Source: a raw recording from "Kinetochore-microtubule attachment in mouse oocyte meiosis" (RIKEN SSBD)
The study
The authors ask how the attachment of kinetochores to microtubules is regulated over space and time during meiosis I in mouse oocytes, including the roles of Aurora B/C kinases and the phosphatase PP2A.

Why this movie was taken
It is one of several recordings of oocytes expressing different PP2A regulatory subunits (PR72, B55 or B56), made to compare where they go. It was not chosen for what it shows. The oocyte expresses PR72 fused to three mEGFPs (green; the file name says "B2alpha", probably B''alpha) and H2B-mCherry (magenta, chromosomes). Kinetochores and microtubules have no marker of their own; no drug treatment is stated. Left: confocal fluorescence, maximum projection of 17 planes 1.5 µm apart, so depth is lost. Right: transmitted light, middle plane only. Each field is about 30 µm wide (0.068 µm per pixel). 60 frames, about 15 min apart, 0 to 887 min; the stage at time 0 is not recorded. One frame is missing and black. Whole-field jumps are probably microscope re-centring. Images are smoothed, gamma 0.8, with fixed contrast per channel set for this movie, so weak green may be mostly background; bleaching is uncorrected.

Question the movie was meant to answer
Where is the PR72 fusion in the oocyte relative to the chromosomes, and does this change over time?

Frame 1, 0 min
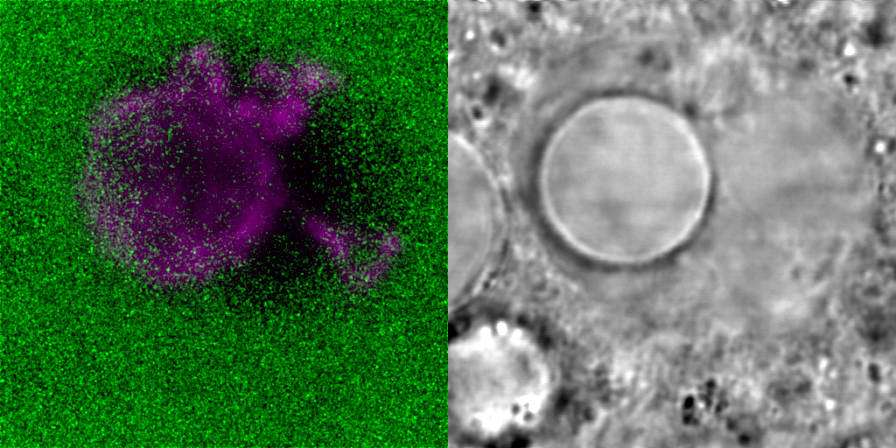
This is a fully grown mouse oocyte still arrested in prophase of meiosis I, with its nucleus, the germinal vesicle, apparently intact. In such oocytes high cAMP keeps CDK1 inactive; when CDK1 switches on, the nuclear envelope breaks down, chromosomes condense, and a spindle assembles without centrioles. Kinetochores then attach to microtubules over several hours, with Aurora B/C destabilising wrong attachments and PP2A opposing that phosphorylation. PP2A's regulatory subunits help decide where it acts, so the movie asks whether PR72 ever gathers near the chromosomes.

At this moment the nucleus is a smooth, organelle-poor region inside granular cytoplasm, holding one large, spherical nucleolus about 11–12 µm across. H2B-mCherry shows chromatin wrapped around that nucleolus as a shell, with several strands reaching into the nucleoplasm. This resembles the "surrounded nucleolus" arrangement, known elsewhere to mark transcriptionally quiet oocytes competent to mature. No individual condensed chromosomes are visible.

The PR72-mEGFP channel is diffuse in the cytoplasm and weakest over the nucleus, suggesting that the envelope excludes the fusion, although autofluorescence could contribute. The sparse green grains over chromatin probably come from noise and from cytoplasm above or below the nucleus in the projection, so they are not evidence of chromosome binding.

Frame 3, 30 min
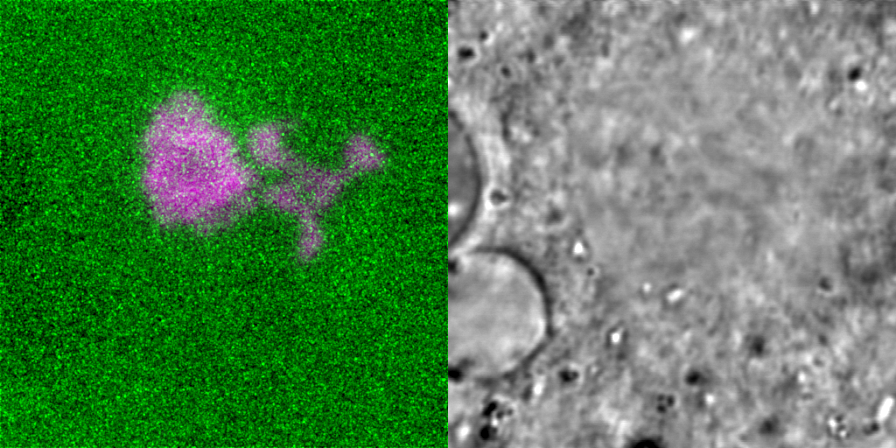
The oocyte has left prophase arrest: its nuclear envelope broke down between 15 and 30 min, which implies that CDK1 has become active. At 15 min the nucleus and its nucleolus were still whole. Now both are gone in transmitted light, leaving only a slightly smoother, organelle-poor patch.

The chromatin, having lost the nucleolus it wrapped, has collapsed from a shell about 13 µm wide into a brighter mass about 7 × 9 µm with lobed strands still attached. Condensation probably drives much of this, concentrating H2B-mCherry, but individual bivalents cannot yet be told apart.

PR72-mEGFP signal now fills the former nuclear space, which supports the idea that the envelope had kept the fusion out. Because the signal got there while organelles remained sparse, soluble fusion explains it better than organelle autofluorescence. The fusion is even about 20–25% brighter in a patch against one flank of the mass than in distant cytoplasm, though not over the chromatin itself. A B56 fusion oocyte filmed the same way shows a similar halo just after breakdown, so this is probably protein filling organelle-poor space rather than recruitment specific to PR72.

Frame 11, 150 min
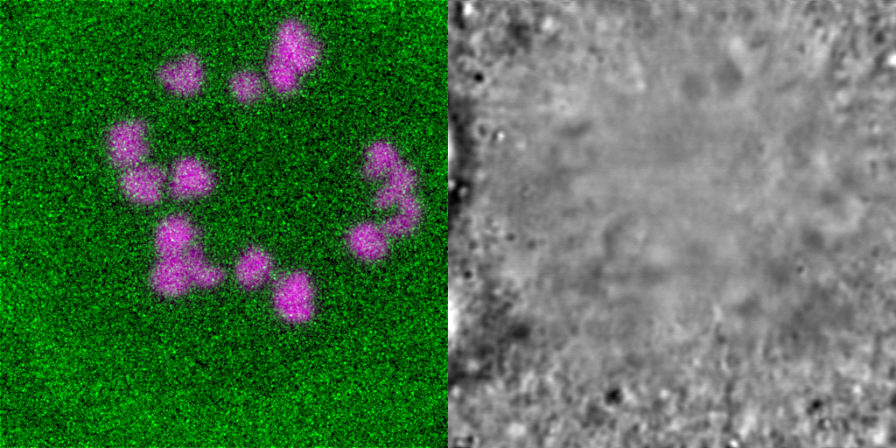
The oocyte has entered prometaphase: its chromatin has resolved into condensed bodies, probably single bivalents or small clusters, which have spread outward into a ring about 20 µm across. The dense mass tightened by 45 min and had split into a lobed chain by 75 min; separation then continued more gradually, while the nucleoplasmic strands shortened into compact bodies on the opposite side. About 14 are distinguishable, but overlap prevents confirming the expected 20.

The ring surrounds a broad organelle-poor zone that probably contains a growing microtubule mass. In other mouse oocytes, chromosomes congress along the surface of a spherical spindle toward its future equator and form a prometaphase belt (PMC12457643), before stable end-on attachment. This ring could be that belt seen end-on, or a projected shell.

PR72-mEGFP reversed its brief filling of this space quickly: by 45 min it was already about 20% weaker around the chromatin than in distant cytoplasm, and it has stayed so as the ring opened. It shows no enrichment on chromosomes. Since the region was organelle-poor but well filled at 30 min, autofluorescence alone does not easily explain the change; partial exclusion by the forming spindle is possible, though focus may contribute.

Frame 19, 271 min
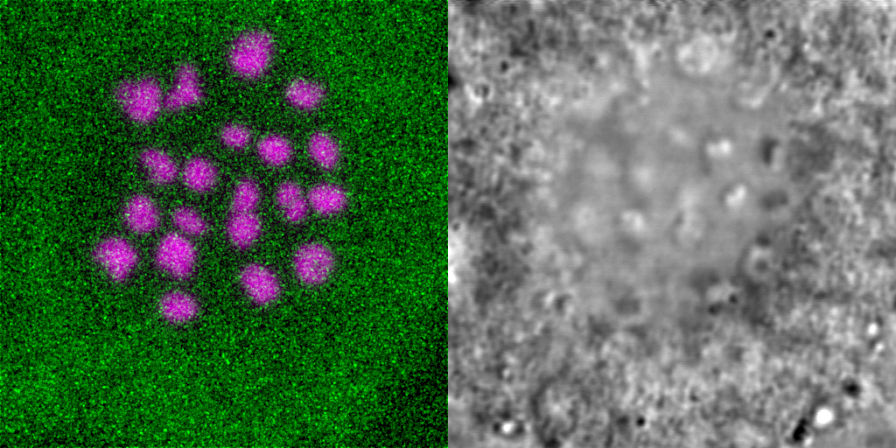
The oocyte is drawing its bivalents into a filled, roughly round array, probably seen along the spindle axis. Chromosomes began to fill the open ring by 165 min and were scattered across its interior by 195 min. After that, neighbours mostly kept their places, while from 226 min the group slowly tightened from about 20 × 21 to 17 × 20 µm across. Twenty bodies can now be counted, matching the 20 bivalents expected in mouse.

The inward movement and later stability suggest that some bivalents left the belt for the spindle interior and that microtubules now hold them more firmly. Around 256 min, many came into focus together in the single transmitted-light plane, which argues against a wide hollow shell. How deep the array is along the viewing axis cannot be told, so it may be a late prometaphase group rather than a flat metaphase plate; attachment is also unconfirmed.

The organelle-poor zone shrank and rounded around them, probably as the spindle compacted. PR72-mEGFP signal is lower there than outside, more clearly than at 150 min, and still shows no enrichment on chromosomes or discrete kinetochore-like foci.

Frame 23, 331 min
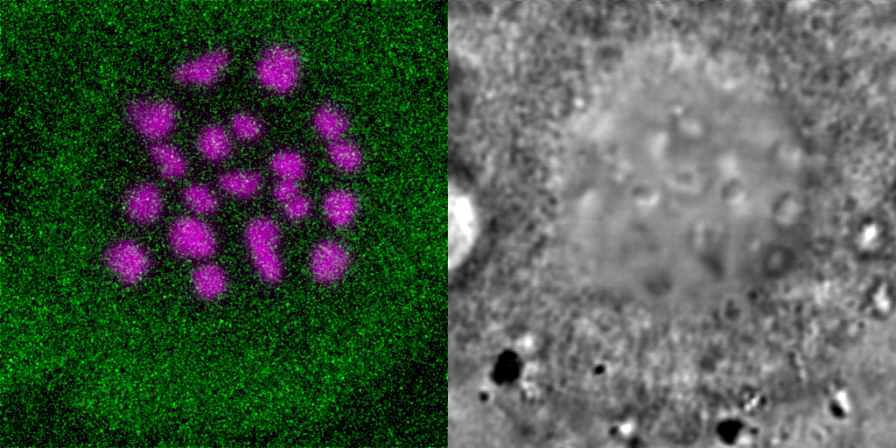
The oocyte is holding its 20 bivalents in the plate-like array while the array keeps tightening, consistent with a spindle that is still compacting. At 271 min the array was not yet round, at about 17 × 20 µm. Its longer axis then shortened steadily to about 17 µm, mainly as outlying bivalents drew inward. Most neighbours kept their order, although by 301 min one central bivalent had shifted 2–3 µm to overlap a peripheral one. The array is therefore constrained but not rigid, probably because microtubules are still adjusting chromosome positions. Most bodies look round, as bivalents would if their long axes pointed along the spindle toward the viewer; none has visibly separated. In other mouse oocytes, stable attachments build up over hours in this period, but attachment cannot be read here.

PR72-mEGFP remains depleted in the spindle region, with no chromosomal or kinetochore-like enrichment. Its dimming by 331 min accompanies dimmer H2B, so bleaching or depth is likelier than loss of PR72.

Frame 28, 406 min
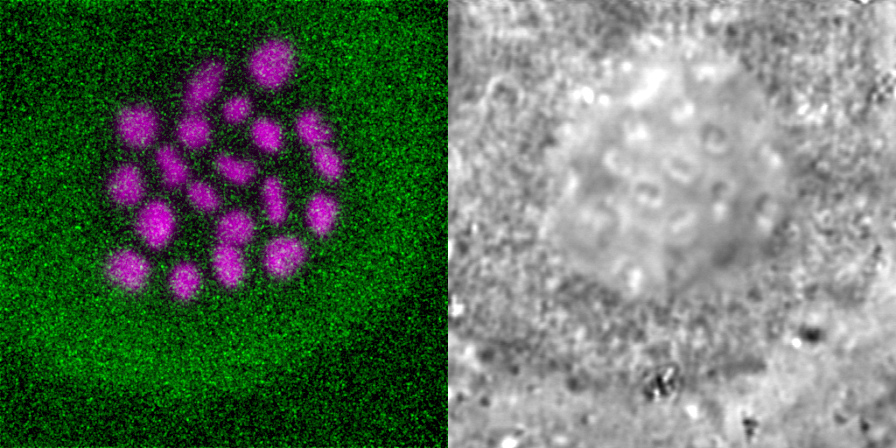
The oocyte remains in meiosis I before anaphase, about 6.3 h after envelope breakdown, with 20 intact bivalents in an array that has largely stopped tightening. It is now about 16 × 18 µm, but its members have spread more evenly: two overlapping pairs have opened up, so almost every bivalent stands alone. Around 361 min, some inner bivalents moved 1–2 µm into contact with neighbours and then drew apart, while most of the ring kept its order. That fits chromosomes tethered to the spindle but still being adjusted by its microtubules.

The nearest edge of the bright cytoplasm now lies about 6–7 µm from the array, down from roughly 9 µm. That edge curves around the array with a radius of only about 14–15 µm, much less than the roughly 35–40 µm radius of a mouse oocyte. The spindle therefore probably lies under the cell's upper or lower surface, with one pole facing it. Migration toward the cortex could have brought it there, but rolling of the cell or a change in imaging depth is also possible.

PR72-mEGFP remains depleted in the spindle region, without chromosomal or kinetochore-like enrichment. Its cytoplasmic signal dipped and recovered, so the dimming at 331 min was probably depth rather than bleaching.

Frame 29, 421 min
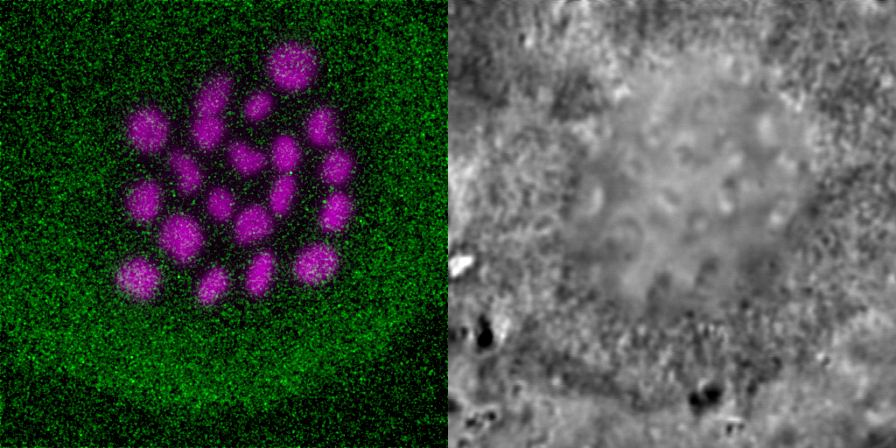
The oocyte is still in meiosis I before anaphase, about 6.6 h after envelope breakdown, with all 20 bivalents intact and the array unchanged at about 16 × 18 µm. The bivalents kept their order but mostly turned together by a few degrees, as expected if the spindle rotated slightly as a unit. Against that shared motion, two inner bivalents moved about 1 µm each. One now touches its neighbour end to end, while two previously touching pairs opened. Microtubules are probably still adjusting individual chromosomes within a stable plate. The spacing between array and cell edge stayed near 6–7 µm, so this interval shows no progress toward the cortex.

PR72-mEGFP remains depleted around the chromosomes, without foci on them. It dimmed in deeper cytoplasm but stayed bright in a crescent under the nearest cell edge. H2B dimmed too, and fewer bivalents were sharp in transmitted light, so a change in focus or light path is likelier than PR72 moving to the cortex.

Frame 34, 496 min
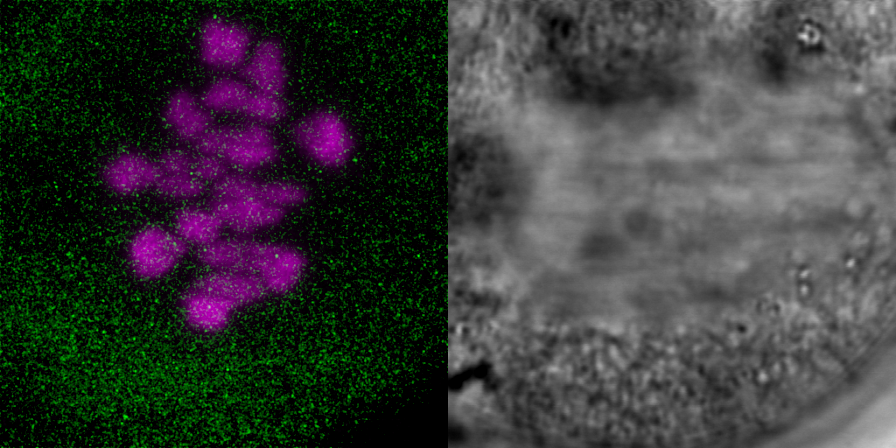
The oocyte's spindle has swung from a nearly end-on view toward a side view, though the whole cell may have rolled. Bivalents began slanting by 436 min. By 451–466 min many appeared as parallel rods 3–5 µm long, and unstained fibre-like streaks now run the same way through an organelle-poor zone over 20 µm long. Paired kinetochores are probably pulled toward opposite poles, stretching many bivalents along the spindle. In mouse oocytes such stretching comes with spindle elongation (PMC12457643), so late elongation could have added to the change in view.

The side view shows that the chromosomes are not yet in a thin plate. From 466 to 496 min the array narrowed only from about 18 to 16–17 µm along the spindle and lengthened from 18 to 21 µm across it. Its central members are rods, whereas several outlying bodies on both sides are still round, as expected for bivalents not yet stretched between the poles. Elsewhere, inner chromosomes stretch before outer ones (PMC12457643). A tilted array could exaggerate the spread, but incomplete alignment is likelier. No two separating sets are visible, so anaphase has not visibly begun.

PR72-mEGFP remains depleted throughout the spindle zone, without chromosomal foci. Its general dimming, with blurrier H2B, is probably optical.

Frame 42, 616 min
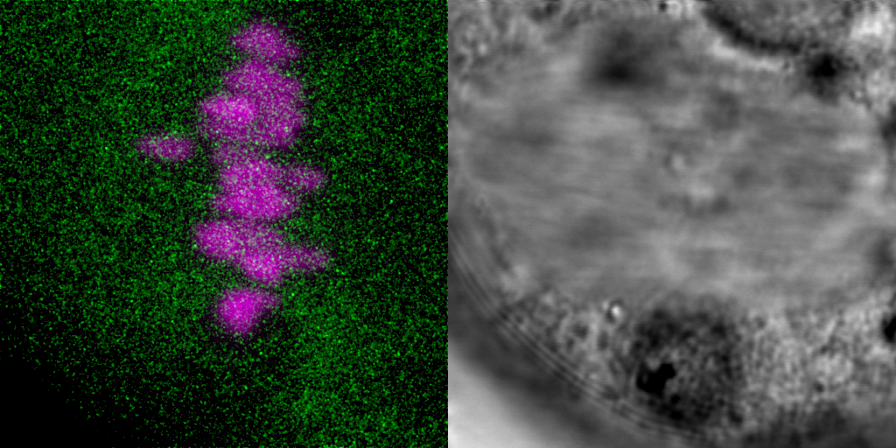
The oocyte now holds most bivalents in a compact metaphase plate seen nearly edge-on, still without anaphase about 9.8 h after envelope breakdown. The plate stayed about 20–21 µm across, while its extent along the spindle fell to about 12 µm by 541 min and 8–10 µm by 571–601 min. Bivalents have probably congressed further, but turning of a tilted plate would look similar. By 616 min one H2B-positive rod lay about 5–6 µm off the plate's midline, so alignment is not stable for every chromosome. It could be a displaced bivalent or a prematurely separated homologue; the rest of the plate has not split.

A separate H2B-channel speck about 1.4 µm across, dimmer than the bivalents, lay roughly 15–17 µm from the plate's centre at 526–571 min before leaving the field. It is too small for a whole bivalent or polar body; a chromatin fragment or debris is possible.

One end of the organelle-poor spindle zone now comes close to the cell edge. Spindle migration, actin-driven in other mouse oocytes, is possible, though cell rolling may contribute.

PR72-mEGFP looks brighter overall at 616 min, and its depletion around the plate is less sharp. It forms no discrete foci there, and scattered grains over chromatin do not establish recruitment.

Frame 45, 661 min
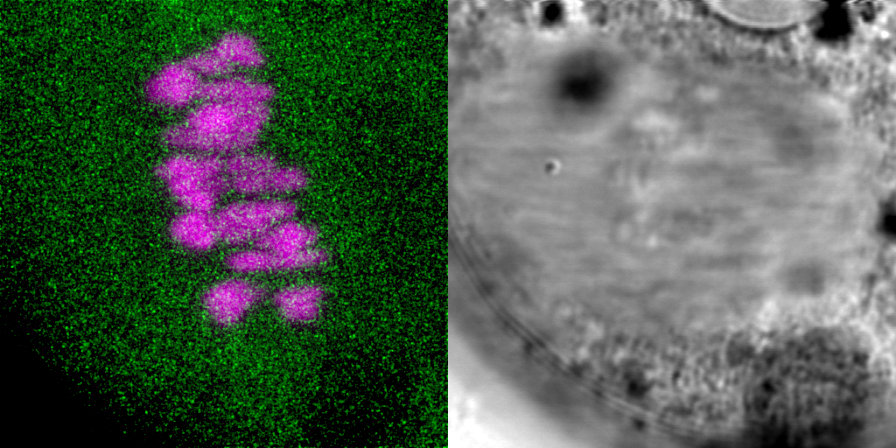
The oocyte is still in metaphase I, about 10.6 h after envelope breakdown, and its alignment remains dynamic. The outlying H2B rod was no longer separate by 631 min, so it probably rejoined the plate. That favours a displaced bivalent being pulled back over a lasting premature separation, although overlap hides its identity.

The plate was about 9–9.5 µm along the spindle at 631 min, then broadened to about 10 µm at 646 min and 11–12 µm at 661 min as its bodies staggered and it slanted across the fibre-like streaks. Several rods still span the midline, some 6–7 µm long, suggesting bivalents under poleward tension or two overlapping end to end. Two bodies at one plate edge now sit about 5 µm apart, but they were already distinct at 631 min and need not be separating homologues. Tilt or loosened alignment explains the broadening better than anaphase.

PR72-mEGFP dimmed at 631 min and recovered, probably optically. Its signal is no longer lowest around the plate: it is as bright between chromosomes as over them, and about 10–20% brighter there than along the fibres toward the poles. The brighter band continues into cytoplasm beyond the plate, so cell thickness or imaging depth explains it better than recruitment; no foci form on chromosomes.

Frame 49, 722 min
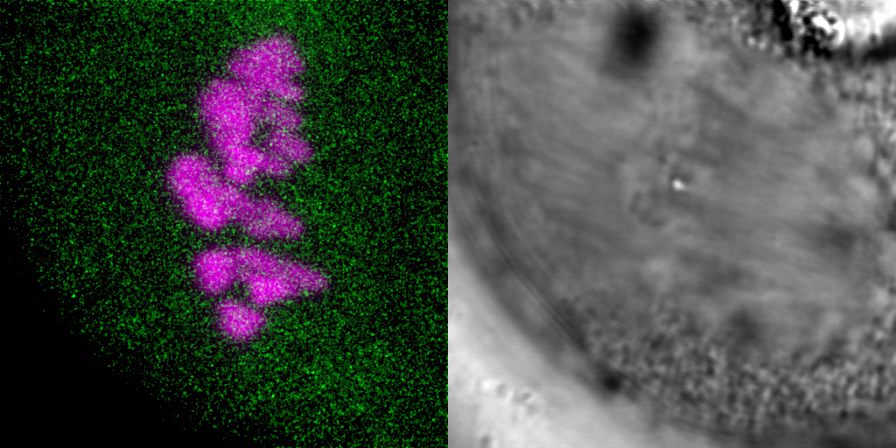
The oocyte is still in metaphase I about 11.7 h after envelope breakdown, with its plate gathered but still being rearranged. The two bodies that lay 5 µm apart at the plate edge drew closer by 677 min, and one ended up as the lone outermost body. That argues against their being separating homologues.

Bivalents drifted a few micrometres toward either pole and back. One protruding at 692 min lay against its neighbour by 707 min. Stretched bodies still span the midline, as expected for bivalents under tension, although overlap could mimic this. Spindle fibres and many rods have tilted together by some 15–20°, so the spindle, or the whole cell, has rotated.

The oocyte is late: in another live-imaging study, anaphase I and polar body extrusion came 7–9 h after breakdown (PMC6168559). Two sister oocytes with the same fusion also appear to have divided by about 500–560 min, so the fusion does not stop division in every cell. Faulty attachments sustaining checkpoint signalling are one possible cause, but a few misaligned bivalents usually do not hold a mouse oocyte (PMC3898714), so several kinetochores would probably have to be affected. Overexpression in this cell or light stress is another possibility.

PR72-mEGFP is dimmer and more uniform around the spindle, without foci on chromosomes.

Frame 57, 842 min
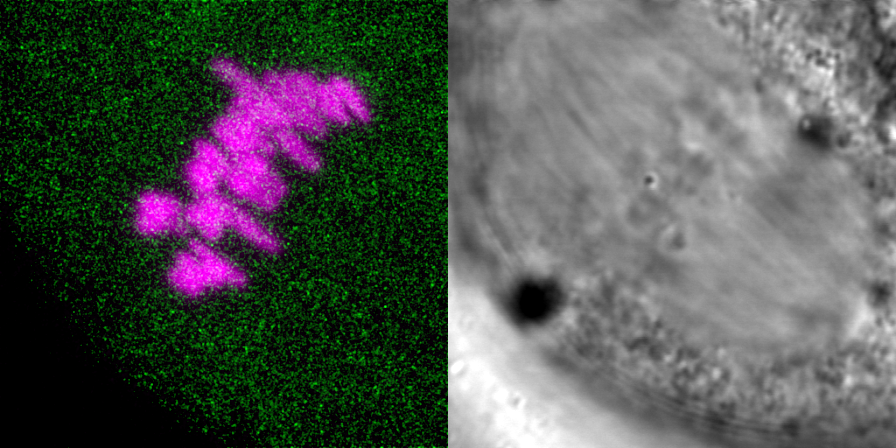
The oocyte is still holding metaphase I about 13.7 h after envelope breakdown, with no visible split into two sets. Its plate became tidier before losing some alignment at the end: by 767 min it had shortened from about 20 to 18 µm across, and by 797–827 min most bivalents lay side by side as parallel rods. Rods, plate and spindle fibres meanwhile turned together by another 20–25°, so the spindle or whole cell is rotating.

By 842 min one bright body had moved out of the plate edge, its centre about 3–3.5 µm from its neighbour's, and a thin rod protruded on the same side. With no matching set moving toward the opposite pole, displaced bivalents are likelier than anaphase, although a prematurely separated homologue or the very start of segregation cannot be excluded. Such straying is compatible with unstable attachments and a checkpoint delay, but does not show that they cause it.

PR72-mEGFP is now roughly as bright around the chromosomes as along the fibres and in the cytoplasm farther from the nearest cell edge, so little of the earlier depletion remains measurable. It forms no foci on chromosomes even as they strayed.

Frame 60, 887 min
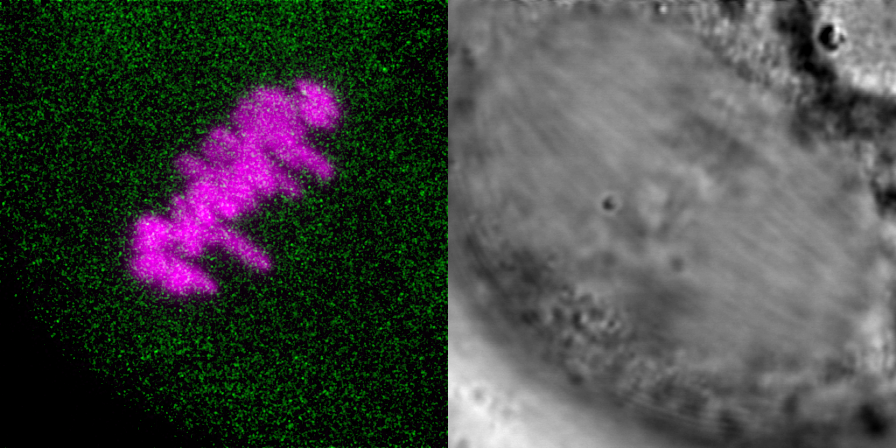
The oocyte ends the recording still in metaphase I, about 14.4 h after envelope breakdown, with no visible separation into two sets and no polar body in this field. The stray body stayed about 3.5–4 µm from its neighbour through 872 min, then drew in to about 2 µm by 887 min. The thin rod on the same side stood out most clearly at 872 min, then disappeared into or behind the plate.

This argues against the start of segregation raised at 842 min and favours bivalents displaced and pulled back. The array correspondingly narrowed from about 12 to 10 µm along the spindle and straightened. A rod on the opposite side still protrudes, so alignment is incomplete. Faulty attachments may be sustaining checkpoint signalling, but nothing here reports the checkpoint; expression or light stress could also explain the delay.

PR72-mEGFP flickered in overall brightness without gathering on chromosomes. Across the movie, its clearest change was entry into the nuclear space at envelope breakdown. A B56 fusion oocyte filmed the same way develops small bright points on its chromosomes during metaphase I, so comparably strong binding by PR72 would probably have been seen; transient or weak kinetochore binding could still escape detection.

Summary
Meiosis I must convert paired chromosomes, the bivalents, into a plate whose kinetochores pull toward opposite poles. Aurora B/C destabilises wrong attachments, and PP2A opposes that phosphorylation. This oocyte started in prophase arrest, with chromatin wrapped around its nucleolus. The envelope broke down between 15 and 30 min, implying CDK1 activation, and the chromatin collapsed into a compact mass. By 150 min it had resolved into condensed bodies in a ring about 20 µm across. Bivalents filled the ring by 195 min, and 20 could be counted at 271 min. The array tightened, was probably seen nearly end-on until about 421 min, then turned toward a side view, which showed it was still about 18 µm deep along the spindle, with round outlying bivalents. By 616 min most bivalents formed an edge-on plate, many as rods parallel to unstained spindle fibres, suggesting poleward tension. Individual bivalents strayed and apparently returned. At 887 min, about 14.4 h after breakdown, the oocyte was still in metaphase I, with no visible anaphase or polar body in the field.

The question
The movie partly answers it. PR72-mEGFP signal is diffuse in the cytoplasm and largely absent from the intact nucleus at 0 min. It enters the former nuclear space by 30 min, the clearest change, and is briefly brightest beside the chromatin, as a B56 fusion also was. By 45 min it is already about 20% weaker around the chromosomes than in distant cytoplasm, and this contrast grows (271, 421 min). From about 616 min the contrast fades; the plate zone then matches or slightly exceeds the fibres beside it, probably through cell thickness or depth. No frame shows reproducible enrichment on chromosomes or kinetochore-like foci, whereas a B56 fusion oocyte filmed the same way develops small foci on its metaphase I chromosomes. Entry into the still organelle-poor nuclear space supports soluble fusion, but later depletion could partly reflect organelle autofluorescence. Noise, projection, focus changes and the missing kinetochore marker mean that weak or brief binding could be missed.

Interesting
First, metaphase persisted while bivalents repeatedly strayed (616, 842–872 min). In another live-imaging study anaphase I and polar body extrusion came 7–9 h after breakdown (PMC6168559). Two of three sister PR72 oocytes appear to have divided by about 500–560 min and one also stayed in metaphase I, so the fusion does not block every cell. A few misaligned bivalents usually do not hold a mouse oocyte (PMC3898714), so broader attachment faults would be needed for a checkpoint arrest; expression level or light stress could also contribute. I am confident of the delay, not its cause. Compare uninjected and mEGFP-only oocytes, stain Mad2, and test Mps1 inhibition.

Second, the spindle turned relative to the nearest cell edge: its fibres made an angle of about 45° with that edge at 661 min and about 10° by 887 min. Whole-cell rotation within the image plane would have preserved this angle, so spindle rotation inside the oocyte is likelier, though out-of-plane tilt remains possible. It could mean failed cortical anchoring of a pole. I am moderately sure; three-dimensional imaging of tubulin, actin and membrane would test it.

Third, bivalents occupied an open ring before filling its centre (150–195 min). This resembles a prometaphase belt (PMC12457643) giving way to alignment, but could be a projected shell. I am fairly sure of the rearrangement, less of its geometry. Unprojected stacks with tubulin and kinetochore markers, plus Kid inhibition, would test it.

